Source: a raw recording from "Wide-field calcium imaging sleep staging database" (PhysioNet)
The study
A collection of GCaMP recordings of 12 mice at 16.81 Hz, scored by the authors in 10 s epochs as wake, NREM, REM or artefact. As its title says, the database concerns sleep staging from wide-field calcium imaging.

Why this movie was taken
It is one recording of many, not chosen for what it shows, and may be uneventful. The minute was picked to hold a change of state if there was one. Live mouse Ms12; one greyscale view of the whole dorsal cortex, front apparently up. GCaMP reports calcium; single cells are not resolved. Authors' scores: 0-30 s awake, 30-60 s NREM sleep. No stimulus is stated. Mid-grey is baseline, white +4.8%, black -4.8%; outside the brain is black. One contrast serves the whole movie and cannot be compared with others. There are 504 frames over 60 s (about 0.12 s apart), each the mean of 2, enlarged 4-fold; a file check finds only about 252 distinct frames. Scale not recorded. The whole-brain mean appears to have been removed, so shared slow waves are hidden and regions can look opposed.

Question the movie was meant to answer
Does the pattern of cortical calcium over space and time differ between the scored states, and if so, where and when?

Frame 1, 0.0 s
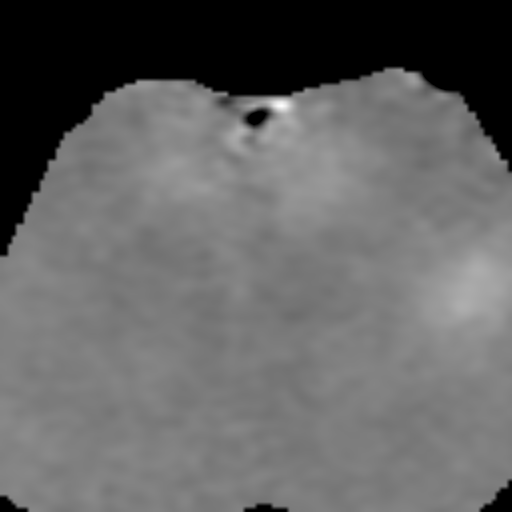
The dorsal cortex of a living mouse is being read out through GCaMP, whose fluorescence rises when calcium enters active neurons. Each point pools many cells, and probably much neuropil, so the signal reports population activity. Thalamic inputs, long-range and callosal connections link motor, somatosensory, visual and midline association areas, which often makes matching areas of the two hemispheres active together. In other work, waking neuromodulators such as acetylcholine and noradrenaline keep cortex depolarised and regionally varied. As they fall in NREM, neurons alternate between shared active and silent periods, producing slow waves. The recording asks whether these regimes leave different calcium patterns across the scored transition at 30 s; with the whole-brain mean apparently removed, only regional departures from any shared wave can show.

The cortex, scored awake, is now close to baseline and weakly patterned. Frontal, probably motor, areas on both sides of the midline are slightly raised, and a stronger patch lies at the lateral edge of one hemisphere, possibly lateral sensory cortex, without an obvious partner. The sharp paired extremes at the front midline are probably a large vessel or tissue movement rather than neuronal calcium. One frame cannot identify wakefulness.

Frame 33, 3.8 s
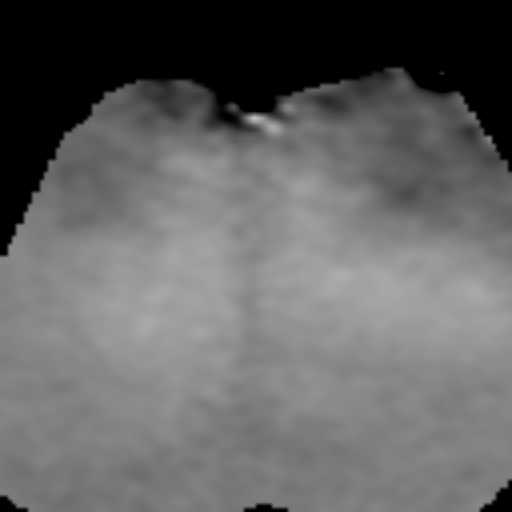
The awake cortex first holds its anterior areas relatively active for about two seconds, then turns this round into a broad contrast with central and posterior cortex high. The lateral patch fades within about 0.5 s and flickers back briefly near 1.6 s, so it marks short local population events. From about 0.3 to 2.4 s frontal and anterolateral cortex, probably motor and anterior somatosensory, is raised in both hemispheres while posterior cortex is mostly slightly low, and the raised zone creeps backward in the second half of this period. At 3.2 s calcium is high in posterolateral cortex, more strongly in one hemisphere, and the front falls. At 3.6 s a medial band is highest, and by 3.8 s central cortex, probably somatosensory and medial motor, is raised on both sides with anterolateral areas low.

The order, back, then midline, then lateral central cortex within 0.7 s, suggests successive recruitment of linked areas more than one front moving steadily forward. Callosal links and shared thalamic or neuromodulatory input probably bring in both hemispheres, perhaps around a movement, though behaviour is not shown. With the mean removed, the frontal fall may be only relative, and blood absorption could contribute. The front-midline extremes keep changing shape and sign, supporting a vessel or motion origin.

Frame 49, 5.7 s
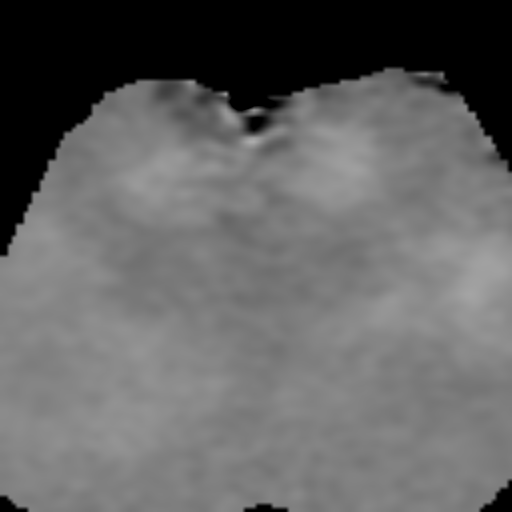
The awake cortex leaves its broad front-to-back contrast and settles into a weaker, more regional pattern. Central calcium stays high on both sides at 4.2 s, and the raised zone reaches further back at 4.4 s, so a simple forward-travelling wave now looks less likely than areas being recruited in shifting combinations. The central elevation weakens by 4.8 s, though small paired patches, probably somatosensory, reappear at 5.4 s. By 5.7 s central cortex is slightly low, paired frontal patches, probably motor, stand out, and one lateral edge is raised again without an equal partner. The low anterolateral areas return close to baseline last, mostly after 5.1 s.

Paired patches fit callosal or shared thalamic drive, while the one-sided patch suggests a more local input. The broad contrast lasted about two seconds, perhaps a brief arousal or movement-related episode. Mean removal means that the anterolateral recovery may partly reflect central activity falling, and a slower blood-volume change could also contribute.

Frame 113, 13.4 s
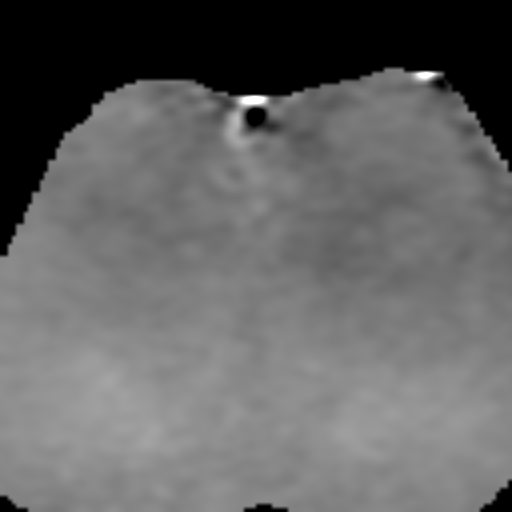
The awake cortex keeps switching between a few bilateral patterns, so front and back alternate as the relatively active side, often within half a second. After a brief anterior rise near 6.0 s, calcium is high across posterior cortex in both hemispheres at 7.0 s and low frontally. A central band takes over near 7.6 s, and by 8.2 s the front is slightly the higher side, though the central and posterior band flashes up again at 8.4 s. Paired frontal patches, probably motor, stand out at 9.5 s while medial central cortex is low. From about 11.2 s anterior cortex, probably motor and somatosensory, stays raised for well over a second. Near 13.1 s three zones coexist: anterolateral cortex raised in one hemisphere, central cortex low, most in the other hemisphere, and posterior, probably visual, cortex high on both sides. By 13.4 s the posterior elevation dominates.

Patterns returning at similar sites suggest that shared connections repeatedly recruit the same networks, which weakens my reading of the earlier contrast as a single arousal episode. The three-zone moment shows that these networks are more than two opposed halves. The one-sided lateral patch also recurs near 9.6 s. Mean removal exaggerates the opposition, and posterior activation need not mean visual input.

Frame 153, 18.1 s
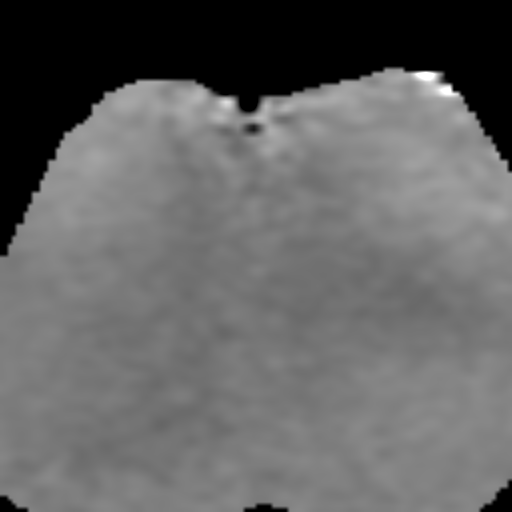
The awake cortex now activates its posterior areas in short repeated pulses within a weak front-back alternation, with no sustained change of regime. The posterior, probably visual, elevation has faded by 14.2 s, when paired central patches, probably somatosensory, are low. By 15.0 s the anterior areas are slightly raised and the back slightly low. Posterior cortex then rises three times, near 15.4, 15.9 and 16.6 s, each time on both sides but more strongly in one hemisphere, and each lasting a few tenths of a second. Between pulses it drops back, near 15.7 s to almost flat and near 16.1 s with anterior cortex slightly raised instead. By 17.3 s it is near baseline, and by 18.1 s anterolateral cortex is raised on both sides, with medial and central areas low.

The pulses return to the same paired sites, which supports recurrent recruitment by callosal or shared thalamic input. Their spacing of about 0.6 s falls in the delta range although the mouse is scored awake, so such pacing alone does not mark sleep; it could also reflect brief drowsiness, movement or chance. Mean removal means that the anterolateral rise may partly reflect a fall elsewhere.

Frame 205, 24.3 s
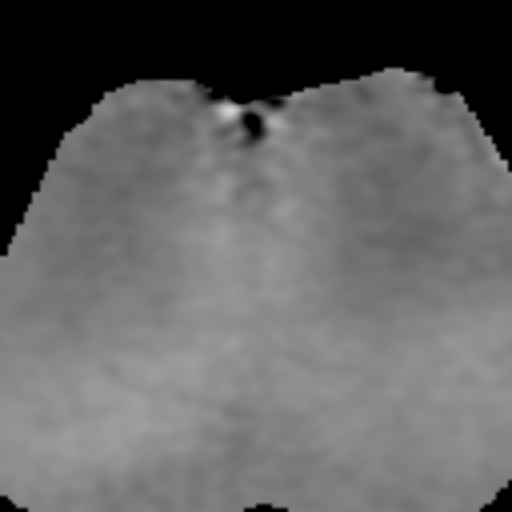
The awake cortex now alternates between anterolateral areas and a medial-posterior set, with both hemispheres largely switching together. Anterolateral cortex, raised at 18.1 s, is slightly low by 19.2 s while medial central cortex rises. Anterolateral cortex is then raised again from about 19.8 s and holds this for over a second, with paired central areas low. At 21.2 s a midline band is high and the areas beside it, probably somatosensory, are low. Weak posterior elevation at 22.3 s gives way to anterior elevation at 23.3 s. By 24.3 s medial and posterior cortex is high and anterolateral cortex low on both sides, a contrast about as strong as the anterior one near 20.5 s but opposite in sign.

In other resting-mouse work, retrosplenial cortex near the midline is opposed to motor cortex, partly because removing the global mean forces opposition (PMC3024435); these areas may be two such networks. The 24.3 s pattern appears within about 0.2 s and resembles that near 3 s, so it probably reflects a recurring waking configuration. Drowsiness could contribute, but nothing here separates it from quiet waking.

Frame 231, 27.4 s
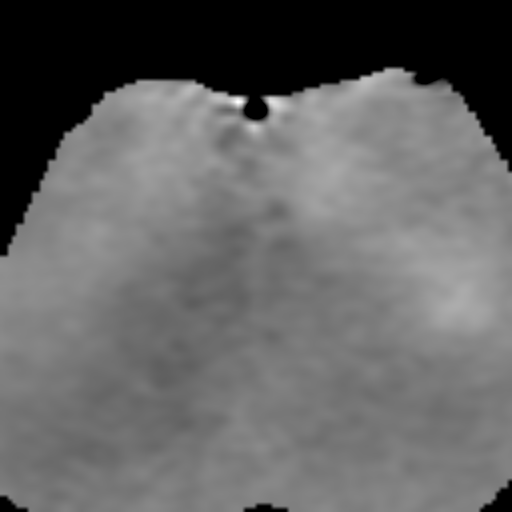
The awake cortex holds a posterior-dominant configuration for about two seconds, then reverses it within roughly 0.4 s. The contrast at 24.3 s is nearly flat by 24.8 s, but posterior cortex, probably including visual areas, rises again in both hemispheres at 25.4 and 25.9 s while frontal areas fall. It weakens at 26.4 s, when a lateral patch, probably sensory, stands out in one hemisphere, and is strong again at 27.0 s, more so on that side. By 27.4 s anterior cortex is raised on both sides and central and posterior cortex low, with the lateral patch still present.

So rapid a reversal fits population activity switching better than slow blood-volume change, though mean removal could sharpen it. The lateral patch surviving the reversal suggests partly independent local or thalamic drive. The low midline strip at 25.9 and 27.0 s probably includes absorption by the sagittal sinus. Drowsiness is possible, but similar reversals occurred earlier in waking.

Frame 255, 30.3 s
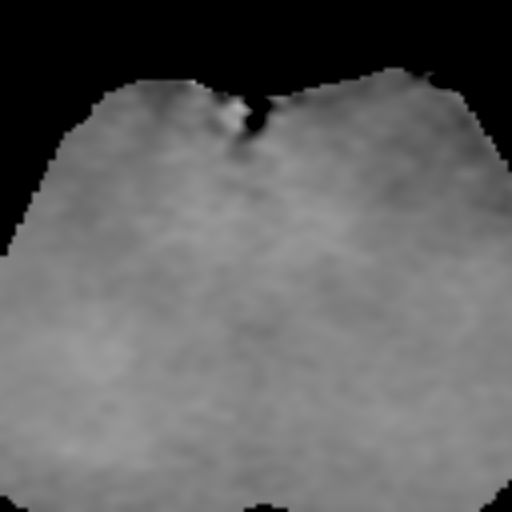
The cortex crosses the scored wake-to-NREM boundary still alternating between its anterolateral and medial-posterior networks, with no abrupt new pattern. The anterior rise strengthens by 27.9 s into matching anterolateral elevations, probably motor and lateral sensory cortex, while central areas fall on both sides. At 28.4 s the raised zone reaches further back along the lateral cortex as its medial part fades, fitting either spread or successive recruitment. The contrast weakens by 28.9 s and is almost gone by 29.3 s. By 30.3 s anterolateral cortex is low, while medial central cortex and one posterior area are slightly raised.

Such bilateral symmetry fits callosal or shared thalamic drive. The one-sided lateral patch has gone by 27.9 s, so its independence from this switch was brief. Neuromodulatory tone may already be falling, but the 10 s scoring cannot time sleep onset precisely, and a shared slow wave would be hidden by mean removal. The 30.3 s pattern resembles earlier waking ones, so it does not itself identify NREM.

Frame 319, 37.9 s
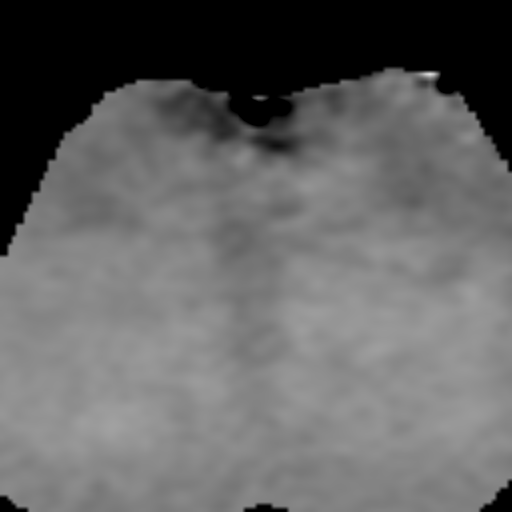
The cortex, now scored NREM, keeps exchanging relative activity between front and back, and in its strongest exchange the raised zone passes forward through the areas between. The lateral patch returns in the same hemisphere near 30.7 s. Paired central areas, probably somatosensory and motor, are raised at 31.6 s with posterior cortex low, and the pattern is nearly flat by 32.8 s. At 34.1 s anterolateral cortex is clearly low on both sides and the back high, most in one hemisphere. By about 34.7 s the elevation lies across central cortex, and by 35.2 s in lateral central cortex, mainly in the other hemisphere. The first posterior site has meanwhile gone from about 1.2% above baseline to 1% below by 35.4 s. Central and lateral areas stay raised in pulses to about 37.7 s, and at 37.9 s central and posterior cortex is high again.

This overlapping sequence over about one second fits spreading activity better than a plain switch. In lightly anaesthetised mice slow waves commonly run from visual toward motor cortex (PMC5401891), so it may be the regional remnant of an NREM wave, but waking cortex made a similar posterior-to-central shift near 3 s. At 37.9 s the enlarged front-midline extremes and low midline strip suggest movement or sinus blood change as well.

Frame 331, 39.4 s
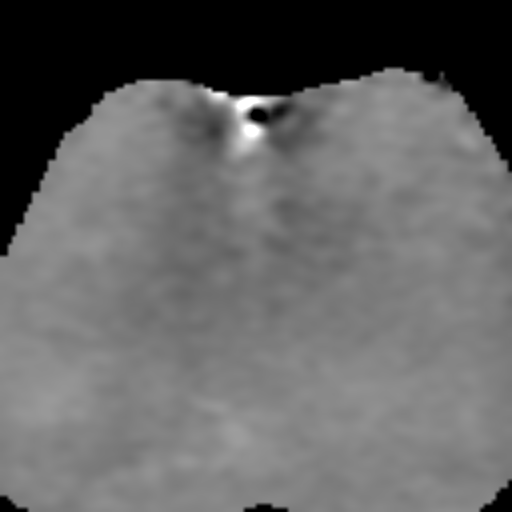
The cortex, scored NREM, lets its posterior-dominant pattern decay, then settles into a weaker medial-to-lateral contrast rather than a full front-back reversal. Anterolateral areas recover close to baseline on both sides by about 38.4 s. Calcium stays slightly raised in lateral central cortex until 38.9 s, more in one hemisphere. Medial central cortex, probably motor and somatosensory, dips intermittently from about 38.4 s, first in one hemisphere, and from 39.1 s is low on both sides; by 39.4 s this low zone extends forward, leaving lateral cortex relatively higher. The paired fall may be a regional silent period coordinated by callosal or thalamic links, but with the mean removed it could equally reflect lateral activation.

The front-midline extremes and an anterolateral brain edge change sign every few tenths of a second, but independently of each other and without a clear rhythm. Irregular tissue movement at the edge and vessel is therefore likelier than one regular breathing beat. The anterolateral recovery persists through this flicker, so the low there at 37.9 s was probably at least partly neuronal away from the midline.

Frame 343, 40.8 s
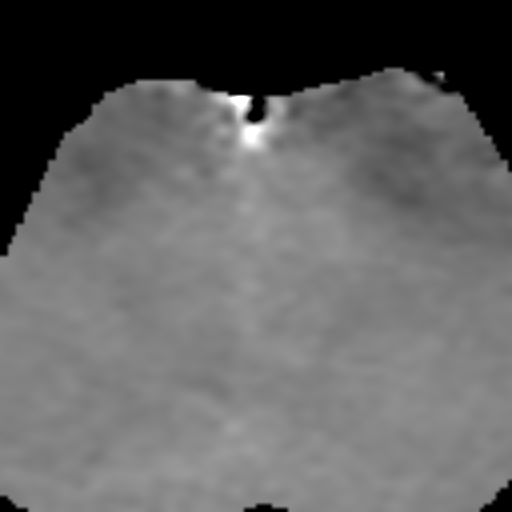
The cortex, still scored NREM, shifts its relatively low zone from medial central areas to anterolateral cortex while its posterior and hindmost areas rise, a medial-posterior configuration that reaches unusually far back. The medial fall persists at 39.6 s. By 39.8 s frontal and anterolateral cortex is low on both sides, more in one hemisphere, while posterior, probably visual, cortex is raised on both, with a posterolateral patch strongest in the opposite hemisphere. The hindmost cortex climbs to about 0.5 to 0.7% above baseline by 40.3 s, more than earlier in the minute. The anterior fall weakens at 40.1 s, returns at 40.3 s, weakens again at 40.6 s and is clearly paired by 40.8 s, with medial central cortex now slightly high.

The low zone may be spreading outward as local populations fall silent, or separate areas may be quietening in turn; its interrupted course favours the second. The waxing and waning about every half second would suit NREM delta activity, but only three troughs are seen, and posterior cortex pulsed at similar intervals in scored waking near 16 s. Mean removal leaves it open whether anterolateral cortex became less active or posterior areas more so. The midline strip is raised too, so blood or movement could contribute.

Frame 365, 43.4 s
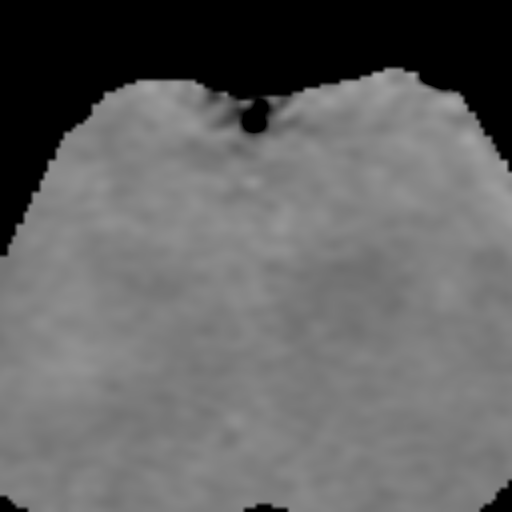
The cortex, scored NREM, holds its anterior-low configuration with interruptions for over a second more, then reverses it. The anterolateral fall weakens by 41.3 s, when a medial band is slightly high, and partly returns at 41.6 s with a raised central patch, probably somatosensory, in one hemisphere. By 42.1 s frontal and anterolateral cortex is clearly low on both sides and central cortex broadly high. The contrast fades through 42.6 s, and at 42.9 s one anterolateral edge is raised first. By 43.4 s anterior cortex is slightly high on both sides and central cortex low, mainly in one hemisphere.

Anterolateral populations are probably leaving a relatively quiet period at different times, with callosal or thalamic links then recruiting both sides; the early edge could partly be movement, as it borders the flickering rim. The uneven return of the fall weakens my suggestion of a half-second delta rhythm. With the mean removed, the rise may be only relative, and waking showed similar reversals.

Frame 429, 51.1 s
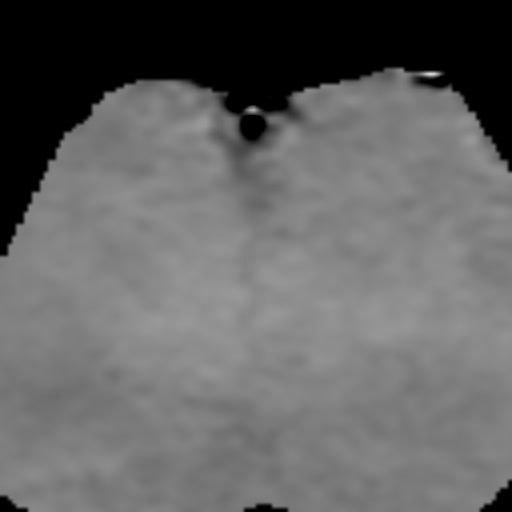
The cortex, scored NREM, makes two anterior elevations separated by a strong central one, then moves into patterns centred on central, probably somatosensory and motor, cortex. Anterolateral cortex peaks on both sides at 43.9 s, about 1.1% above baseline, and is low by 44.7 s as central cortex rises, first mainly in one hemisphere and then across both medial central areas near 45.0 s. The frontal rim rises from 45.9 s and peaks near 46.3 s with central cortex low bilaterally; the midline strip brightens with it, so blood or movement may add to this one. A central patch stands out in one hemisphere at 47.2 s and weakly in the other at 48.5 s, and medial central cortex is raised at 49.7 s. At 50.3 s a focal central patch appears in one hemisphere and its mirror partner follows about 0.1 s later, both reaching about 1.1%. By 51.1 s only a broader, fainter central elevation remains.

The focal pair is the clearest sign here of matching sites acting together, either through callosal excitation or through thalamic drive reaching one side slightly sooner. It could be a local NREM active period, but waking showed paired patches too. The low strip growing backward from the front by 51.1 s follows the probable sinus, so blood absorption or movement is likelier than neuronal silence.

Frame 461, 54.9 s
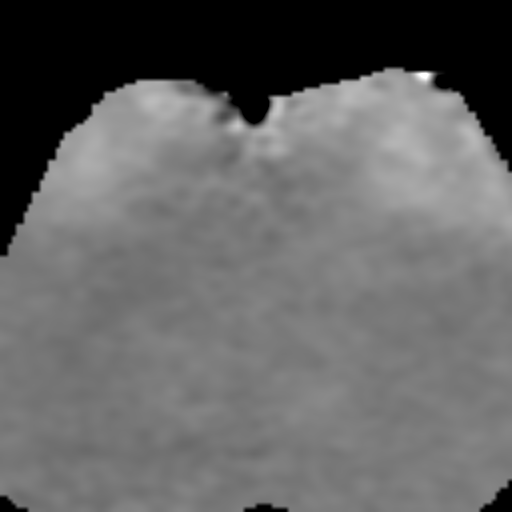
The cortex, scored NREM, leaves its central pattern and alternates faster between posterior and anterior areas, about once a second. By 52.4 s anterolateral cortex is low on both sides while medial central and posterior cortex is raised. Anterior cortex then rises, mainly in one hemisphere, and at 53.6 s paired bands, probably somatosensory, are low between it and raised posteromedial patches. Posterior elevation is stronger and broader by about 54.2 s. Within another 0.3 s anterolateral cortex takes over, and it is high bilaterally at 54.9 s with the rest slightly low.

The 53.6 s pattern shows again that two opposed networks are too simple a description: mean removal forces some opposition, but not this arrangement. Callosal or thalamic links could be silencing the paired bands together, perhaps as a local NREM silent period, but a comparable three-zone pattern appeared in scored waking near 13.1 s. The final reversal also resembles waking ones. The midline strip fades by 53.0 s and partly returns at 54.3 s, favouring movement over slow blood-volume change.

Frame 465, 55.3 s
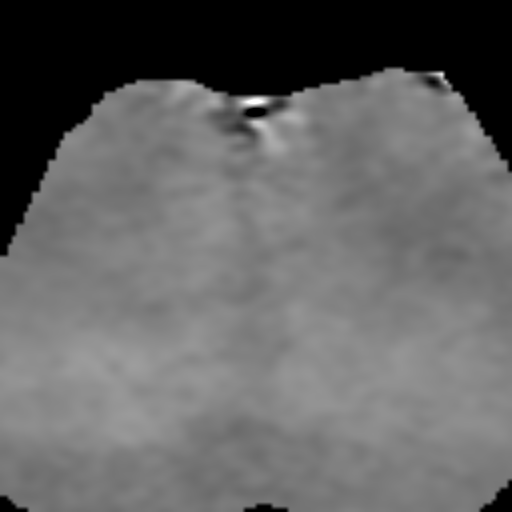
The cortex, scored NREM, hands relative activity from its anterolateral areas to a central and posterior set within about 0.3 s. The paired anterolateral elevation weakens at 55.0 s and is nearly gone by 55.1 s, before any strong posterior rise. At 55.2 s central to posterolateral cortex is raised on both sides, and by 55.3 s the elevation is concentrated in a posterior band, probably parietal to visual, stronger in one hemisphere. Anterolateral cortex is then slightly low on both sides, and the hindmost cortex is also low.

In lightly anaesthetised mice, slow waves travel along the front-back axis in either direction, and slow waves also occur in resting wakefulness (PMC5401891); with the mean removed such a wave could leave this sequence. However, the nearly flat moment shows no raised zone crossing the middle, unlike the forward shift between 34.1 and 35.2 s, so separate networks may instead be recruited in turn through callosal or thalamic links. The speed argues against blood-volume change, but waking cortex reversed about as fast near 27 s, so this is not specific to sleep.

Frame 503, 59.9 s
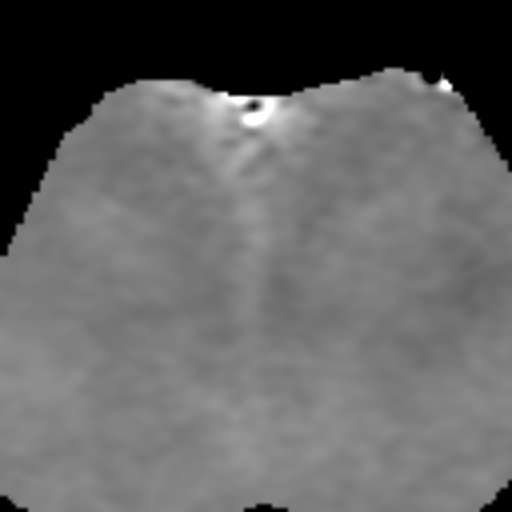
The cortex, still scored NREM, runs through several anterior-posterior exchanges in quick succession, then drops into weaker patterns. At 56.1 s paired frontal areas, probably motor, and the lateral patch in one hemisphere are raised about 1.2% while posterior cortex is low. Posterior cortex rises briefly near 56.7 s, anterolateral areas on both sides near 57.2 s, posterior cortex again at 57.6 s with the front low, and once more near 58.1 s after a short anterior return. Paired central areas, probably somatosensory, then rise beside a low medial zone at about 59.0 s, and by 59.9 s little regional contrast remains.

The paired changes again fit callosal or shared thalamic drive. Across the last ten seconds the exchange repeats at about 0.7 Hz, faster than earlier in the minute, which could be the regional remnant of NREM slow waves, but it is one short stretch, and posterior cortex also pulsed quickly in waking near 16 s. The midline strip is now raised, opposite to 51.1 s, so it probably reflects blood or movement at the sinus.

Similar networks alternate before and after 30 s, so no spatial pattern is specific to sleep here. That does not show the states are alike, because mean removal would hide shared NREM slow waves.

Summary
GCaMP reports pooled calcium in cortical populations, which callosal, long-range and thalamic connections probably coordinate across the hemispheres. In this mouse, relative activity repeatedly passed between anterior or anterolateral areas and medial or posterior areas, usually on both sides. During scored waking, anterior cortex was high until about 2.4 s, a reversed contrast followed near 3 s, a three-zone pattern appeared near 13.1 s, and posterior cortex pulsed at 15.4, 15.9 and 16.6 s. A posterior pattern reversed within about 0.4 s by 27.4 s. The cortex crossed the 30 s boundary without an abrupt change. During scored NREM, a posterior elevation at 34.1 s moved forward to lateral central cortex by 35.2 s, anterior-low patterns recurred from 39.8 to 42.5 s, a focal central pair rose at 50.3 s, and front and back alternated at about 0.7 Hz in the last ten seconds. Contrast was weak by 59.9 s. Speed favours neuronal switching over slow blood-volume change, but the whole-brain mean is almost constant, so each opposition is relative. The front-midline extremes are probably vascular or movement-related.

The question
This movie answers the question only partly: cortical patterns vary over space and time, but I found no reliable difference between the scored states. Similar bilateral contrasts occurred awake (24.3, 25.9 and 27.4 s) and in NREM (34.1, 42.1 and 54.9 s), three-zone patterns in both (13.1 and 53.6 s), and the fastest reversals were equally fast. Matching anterolateral areas stayed about as correlated (0.90 awake, 0.86 in NREM), and so did posterior areas (0.84 and 0.79). The clearest candidate difference is in timing: front-back switches rose from 17 awake to 22 in NREM, with the 0.7 Hz alternation in the last ten seconds. In another recording of this mouse, NREM epochs also switched more often than waking ones (10 and 13 against 5 to 8 per 10 s), but one waking epoch of an all-awake recording reached 16. The difference is therefore suggestive only. Mean removal would hide shared NREM slow waves, and 10 s scores cannot time sleep onset.

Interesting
1. One hemisphere's lateral cortex became active without an equal partner awake (0, 5.7, 9.6 and 27.3 s) and in NREM (30.7, 35.8 and 56.2 s). It could be receiving whisker, limb or local thalamic input. I am sure it recurred, but the opposite lateral edge varies about half as much or less in all four recordings of this mouse examined, so the partner may simply be poorly viewed. Tilting the view to that side, with whisker and limb video, would test this.

2. Some handovers passed through an almost flat moment (55.1 s), while another moved as an overlapping zone from posterior to lateral central cortex (34.1 to 35.2 s). Switching between networks and travelling waves may both occur; this is tentative. Phase maps with the mean restored, and laminar electrodes at both sites, would separate them.

3. The midline strip, probably the sagittal sinus, was low at 3.8, 25.9, 37.9 and 51.1 s but raised at 46.2 and 59.9 s, and varied about equally in both states. I am moderately confident of a non-neuronal origin. In other mice cortical blood-volume oscillations grow in NREM (PMC7758068), which this strip does not show; movement is an alternative. Simultaneous reflectance imaging, motion tracking and a calcium-insensitive fluorophore would distinguish them.

